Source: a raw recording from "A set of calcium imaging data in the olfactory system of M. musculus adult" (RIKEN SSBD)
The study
In vivo two-photon GCaMP imaging of the adult mouse olfactory system (sensory neuron cell bodies, their axon terminals in glomeruli, and mitral/tufted cells), comparing activity during different nasal airflows and odor dilutions.

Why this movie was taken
One of many recordings, of mitral/tufted cells in the olfactory bulb (dendrites in glomeruli, inferred; GCaMP variant not recorded). Amyl acetate 1:10000 and one artificial sniff per 0.6 s are inferred from labels and signals. Stimulus times are not recorded; the first of six odor presentations is inferred at about 48 s. Both panels show the same 509 x 24 µm strip, 0.66 µm per pixel. Top: fluorescence, fixed contrast, lightly smoothed. Bottom: dF/F against the mean of 41-46 s, 4 µm blur: black no change, red +30%, yellow +80%, white +150% or more, blue -25%, cyan -50%. 188 frames, 0.106 s apart, each a mean of 3 scans, cover 41.0-60.8 s of 315 s. Detector offset, motion and bleaching are uncorrected.

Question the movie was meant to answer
Does mitral/tufted cell calcium change with this odor and airflow, and if so where and when?

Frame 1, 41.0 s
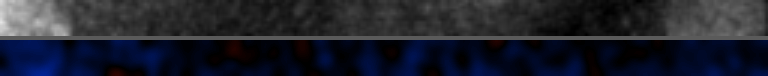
Mitral and tufted cells are the olfactory bulb's output neurons. Each usually sends one apical dendrite into a single glomerulus, where axons of sensory neurons sharing one odorant receptor release glutamate onto it, directly and by way of external tufted cells. Periglomerular and short-axon cells restrain that drive, and calcium entering during depolarisation and spiking brightens GCaMP. In other work, nasal airflow alone can pace these cells, because sensory neurons also respond to mechanical pressure. The experiment asks how dilute amyl acetate, drawn in by artificial airflow, changes this activity, and which glomeruli take part.

About seven seconds before the inferred odor onset, the strip is at rest. GCaMP is brightest in a patch at one end, moderate in a broader patch at the other, and weak between them; the two patches are probably dendritic tufts of separate glomeruli, though resting brightness reflects expression and dendrite density as well as calcium. The brightest patch sits modestly below its own 41–46 s mean, and the rest lies near baseline with small scattered deviations that look like noise. That dip could be the trough between sniff-driven calcium rises, but a single frame cannot separate this from slow drift or tissue motion.

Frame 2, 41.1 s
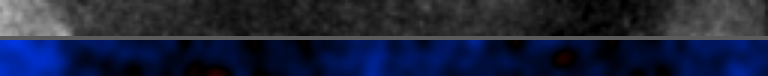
The glomerular tuft at the bright end is losing GCaMP signal. Over 0.1 s the whole patch dims together, from modestly below its 41–46 s mean to roughly 20% below it. Because the patch falls as a unit, and further than the scattered flicker around it, this is unlikely to be pixel noise.

If the fall is calcium, the mitral and tufted dendrites sharing this glomerulus are probably between bouts of sensory input, with pumps and exchangers clearing calcium and GCaMP releasing it. Being below the mean then simply means that the average includes higher moments, so it need not indicate inhibition. That fits the inter-sniff trough suggested earlier, but a rise at the next sniff is needed to support it.

The rest of the strip, including the tuft at the other end, also slips slightly below baseline. Such a shared dip could reflect weak common airflow drive, or a small shift of the brain out of focus with breathing or heartbeat. No odor response is expected yet.

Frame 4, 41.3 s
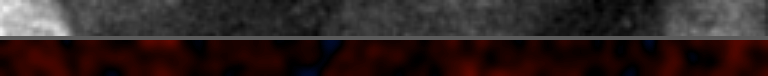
The mitral and tufted cell dendrites in the bright glomerulus are probably taking up calcium again, as expected if a new sniff has renewed their input. Their GCaMP signal climbs from about 20% below its mean to slightly above it in 0.2 s, with the tuft rising as a unit in both steps. This is the rise the inter-sniff trough idea needed. With odor still several seconds away, the likely drive is airflow itself, through pressure-sensitive sensory neurons, spontaneous release or external tufted cell bursting.

The tuft at the other end and the weak neuropil between them also cross from just below to just above baseline, mostly in the last 0.1 s. The bright glomerulus makes the largest swing, which suggests stronger coupling to this rhythm. However, such a strip-wide rise could also come from tissue returning to focus, although the tuft borders stay nearly in place. One rise does not establish a rhythm; repetition near every 0.6 s would.

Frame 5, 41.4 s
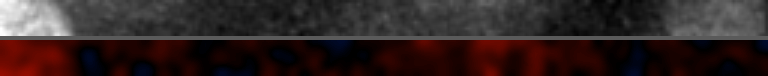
Mitral and tufted dendrites in the bright glomerulus are still gaining calcium, while most of the strip is not. Their GCaMP signal moves from slightly above the mean to roughly 15% above it, fairly evenly across the tuft, so the climb from the trough has now lasted about 0.3 s. The tuft at the other end and much of the neuropil slip back toward baseline. This divergence weakens the idea that a strip-wide return to focus explains the whole rise, although local tissue movement remains possible.

A shared glomerular input would explain why the tuft rises as a unit: sensory axons and external tufted cells excite its dendrites together, and mitral dendrites within one glomerulus are known to be electrically coupled. A dim stretch nearer the far tuft also rises modestly. It may be a weakly labelled glomerulus joining in, but its low resting signal makes small fluctuations look large, so it needs to recur.

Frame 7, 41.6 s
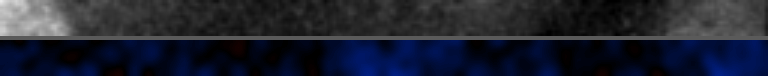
The mitral and tufted dendrites in the bright glomerulus have probably lost the extra calcium gained in the last rise. Their GCaMP signal holds near its high for about 0.1 s, then drops across the whole tuft within one frame to slightly below the mean. From trough through peak and back down takes about 0.5 s, compatible with a 0.6 s sniff cycle, but this is still only one cycle.

The far tuft and part of the neuropil between dip below baseline slightly earlier, then most of the strip falls together. Ending input, with calcium clearance and perhaps periglomerular inhibition, could explain this. However, so abrupt and widespread a drop is quick for many GCaMP variants, so a shift in focus regains weight after I discounted it at 41.4 s; both may contribute. The dim stretch near the far tuft also loses its modest rise, so it is not yet a convincing additional glomerulus.

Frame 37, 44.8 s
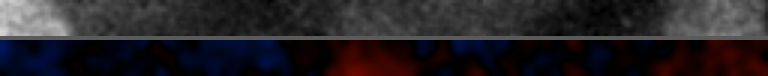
Before any odor, the mitral and tufted dendrites still follow a repeating input, with some glomeruli running slightly ahead of others. In the latest cycle the bright tuft climbs from about 15% below its mean to just over 20% above within 0.2 s, and is low again 0.2 s later. Averaged over the cycles so far, the period is 0.6 s, matching the artificial sniff. The same strip imaged under continuous airflow lacks this rhythm, which strongly supports airflow as the pacemaker.

The far tuft and a dim mid-strip patch are already above baseline at 44.8 s while the bright tuft still lags below its mean. The patch rises as a unit in several cycles, so it is probably a third, weakly labelled glomerulus. The dim stretch between it and the far tuft also rises in most cycles, recurring as I asked at 41.4 s, but is only at baseline now.

On average the far tuft and the patch lead the bright tuft by only about 30–45 ms, less than one frame. Differing sensory input or local inhibition could set such a lead, and it argues against one common focus shift as the whole cause. However, even the darkest stretch follows nearly in step, so each air pulse may also move the tissue slightly. The peak exceeds the 41.4 s one, but cycles simply vary.

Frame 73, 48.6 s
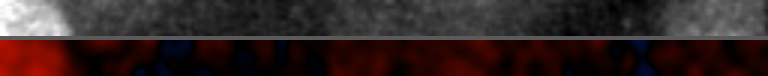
Mitral and tufted dendrites are still following the sniff-like rhythm, with no clear odor response 0.6 s after the inferred onset. In the bright glomerulus, GCaMP falls from about 10% above its mean to about 20% below over 0.3 s, then climbs to roughly 20% above by 48.6 s. The 0.6 s cycle fits airflow-paced input. Its peak is no larger than the earlier one of just over 20%, and weaker cycles reached only 5–14% in between, so calcium is neither building up between sniffs nor leaving its usual range. Odor may not yet have reached the epithelium, or this dilution may drive these glomeruli weakly; the onset time is itself uncertain.

The far tuft again recovers before the bright one, while the dim stretch beside it stays raised longer during the fall, supporting small glomerulus-specific differences in timing. The mid-strip patch, however, is still below baseline when the far tuft rises, so its early lead at 44.8 s was not a fixed phase. Residual tissue motion could contribute to the strip-wide trough.

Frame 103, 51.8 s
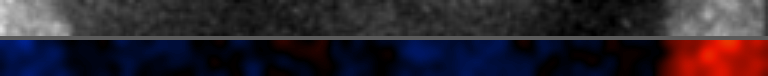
Mitral and tufted dendrites in three glomeruli have now fired a strong, probable odor response, locked to two successive sniffs. At 48.9 s the far tuft jumps within one frame from just below baseline to nearly double its resting GCaMP signal, while the bright tuft is still in its sniff trough. It peaks near 120% above baseline at 49.0 s, is back by 49.5 s, and rises again to about 60% at 49.7 s. The mid-strip patch follows about 0.1 s later and reaches about 44% and 42%, confirming it as a separate glomerulus. The bright tuft's airflow-paced peaks grow to 29% and 38%, against at most about 20% before. Far before bright probably means stronger or earlier sensory input; signals confined to each tuft's own borders cannot be a shared focus shift.

The neuropil beside the bright tuft loses its usual rise on the second sniff. Earlier-activated glomeruli are known to suppress the output cells of others (PMC12236928), so lateral inhibition is a plausible cause.

By 50.3–50.5 s the far tuft sinks about 10% below baseline as the bright one rises, perhaps through adaptation or periglomerular inhibition. It then climbs again from 50.8 s to a plateau of about 25% by 51.4–51.8 s that barely follows the sniffs. Lingering odor, rebound after offset, or slow excitatory drive could sustain it. The bright tuft and the patch are back to airflow-paced cycling. Without stimulus times, odor remains the inferred cause.

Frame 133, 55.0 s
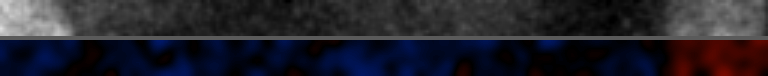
The far glomerulus's mitral and tufted dendrites are losing the slow calcium plateau that followed the two odor bursts. Their GCaMP signal crests near 28% above baseline at 52.0 s, is at 12–16% around 53 s, and moves between about 0 and 8% by 54.7–55.0 s. The bright tuft still swings from about 17% below its mean to 14% above, and the mid-strip patch cycles as before odor, so bleaching or strip-wide focus drift does not explain this local loss.

The decline takes about 2.5 s, whereas the same tuft cleared a far larger burst in under half a second. Pumps, exchangers and GCaMP unbinding are therefore fast enough; probably the drive itself is fading, as amyl acetate leaves the epithelium, sensory neurons adapt or inhibition builds. Its 0.6 s rhythm is also shallow, roughly half its pre-odor size, although other glomeruli keep theirs. That suggests saturation, adaptation or inhibition of the airflow input specific to this glomerulus.

Airflow pacing persists elsewhere: the bright tuft's troughs are about 0.6 s apart, the mid-strip patch peaks roughly 0.1 s before it in the latest cycle, and the far tuft again recovers first. The whole sequence has occurred only once here.

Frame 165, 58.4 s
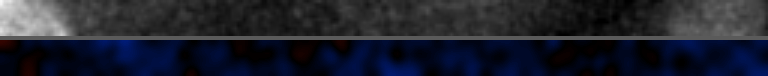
The far glomerulus's mitral and tufted dendrites have now lost the probable odor response entirely, and their airflow-paced rise remains weak. At 55.0 s their GCaMP was still about 8% up, and one cycle reached 9% at 55.7 s. The peaks then shrink to about 2% and finally to just below baseline, with troughs about 7% below the pre-odor mean. Fading drive explains the return. The mild undershoot could reflect sensory neuron adaptation or lingering inhibition by periglomerular cells, though slow bleaching or drift could produce a change this small.

Airflow drive probably continues elsewhere at its pre-odor size. The bright tuft holds a trough about 16% below its mean, then reaches about 10% above within 0.3 s. The mid-strip patch rises to roughly 5% above, starting about 0.1 s ahead of the bright tuft, as at 55.0 s. The far tuft's lead is hard to see in this shallow cycle, but averaged over the interval it still runs about 50 ms ahead. Its rhythm stays near half its pre-odor depth while the other glomeruli keep theirs, so a local loss of input or gain fits better than a common optical change.

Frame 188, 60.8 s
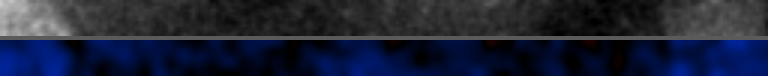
The mitral and tufted dendrites are back to airflow-paced cycling, with no sign of odor drive. In the bright glomerulus, GCaMP goes from about 18% below its mean to about 15% above in 0.3 s, then falls to roughly 11% below by 60.8 s, much like the pre-odor cycles. The mid-strip patch peaks with it at about 6%, so the 0.1 s lead I noted at 55.0 and 58.4 s is not fixed.

The far glomerulus barely reaches baseline, then drops to about 5% below while the other two are still above their means, and to about 9% below by 60.8 s. That early, local fall argues against focus alone. Its weakened rise now recurs over several cycles, which fits sensory adaptation or lingering inhibition, though slow drift or bleaching may contribute to its lowered mean.

Over this excerpt, airflow probably paces several glomeruli. The probable amyl acetate response recruited three of them in two sniff-locked bursts at 48.9–50.0 s, strongest and earliest in the far one, which alone added a slow plateau at about 51–54 s. The later odor presentations would have to confirm it.

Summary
Mitral and tufted cells receive glutamatergic drive in their glomeruli and send odor signals out of the bulb; GCaMP reports calcium in what are probably their dendritic tufts. From 41 s, before odor, calcium in the bright glomerulus rises and falls every 0.6 s, by about 15% either side of its mean. The far glomerulus and a weakly labelled mid-strip one follow the same rhythm, about 30 ms ahead on average. The same strip under continuous airflow lacks it, so the air pulses set the rhythm, probably through sensory neurons; some pulse-driven tissue movement in depth is not excluded.

About 1 s after the inferred odor onset, all three glomeruli respond on two successive sniffs. The far one leads at 48.9 s and reaches about 120% above baseline, then about 60%; the mid-strip one reaches about 44% and 42%, and the bright one 29% and 38%. The far glomerulus then dips about 10% below baseline at 50.3–50.5 s, climbs to a plateau near 25–28% at 51.4–52.2 s, and fades to near baseline by 55–56 s. Its airflow rhythm afterwards is only about half its earlier depth.

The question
Yes, with odor as an inferred cause. Calcium changes rhythmically before odor in every glomerulus seen, tied to periodic airflow. Three glomeruli then show probable odor responses at 48.9–50.0 s, against pre-odor peaks of at most about 13% in the far, 16% in the mid-strip and 22% in the bright one. Only the far one adds a slow second phase. These events stay within glomerular borders, which excludes a shared focus shift.

The continuous-airflow recording shows a similar far-glomerulus sequence: two bursts of about 140% at 49.5 and 50.2 s, then a plateau. So neither bursts nor plateau need artificial sniffs, although here the bursts fall in step with them. The mid-strip response is only about half as large there. Stimulus times are missing, motion is uncorrected, only one presentation is covered in each file, and no odor-free recording was compared.

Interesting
1. The far glomerulus responds in two forms: fast bursts that clear in under half a second, and a plateau that takes seconds to fade. Because clearance is fast, the plateau probably needs continuing drive. Lingering odor, rebound after offset or slow excitation could supply it; glutamate input onto these dendrites is itself known to vary widely in timing (PMC8059884). I am confident of the two forms, not of the cause. Recorded odor times with imaging of sensory axon terminals would separate them.

2. After the response, the far glomerulus keeps only about half of its airflow rhythm while the other two keep theirs, and its mean sits about 4% low. Sensory adaptation or lingering local inhibition could cause this. Confidence is moderate for the weaker rhythm and low for the lowered mean, which drift or bleaching could produce and which also appears under continuous airflow. Blocking GABA receptors locally, with a calcium-insensitive reference label, would help.

3. The neuropil beside the bright tuft loses its airflow-paced rise on the second odor sniff, at 49.6–50.0 s. This may be lateral inhibition from the strongly driven glomeruli, as reported elsewhere (PMC12236928). Confidence is low to moderate, since the signal is weak and seen once. The five later presentations would test it.

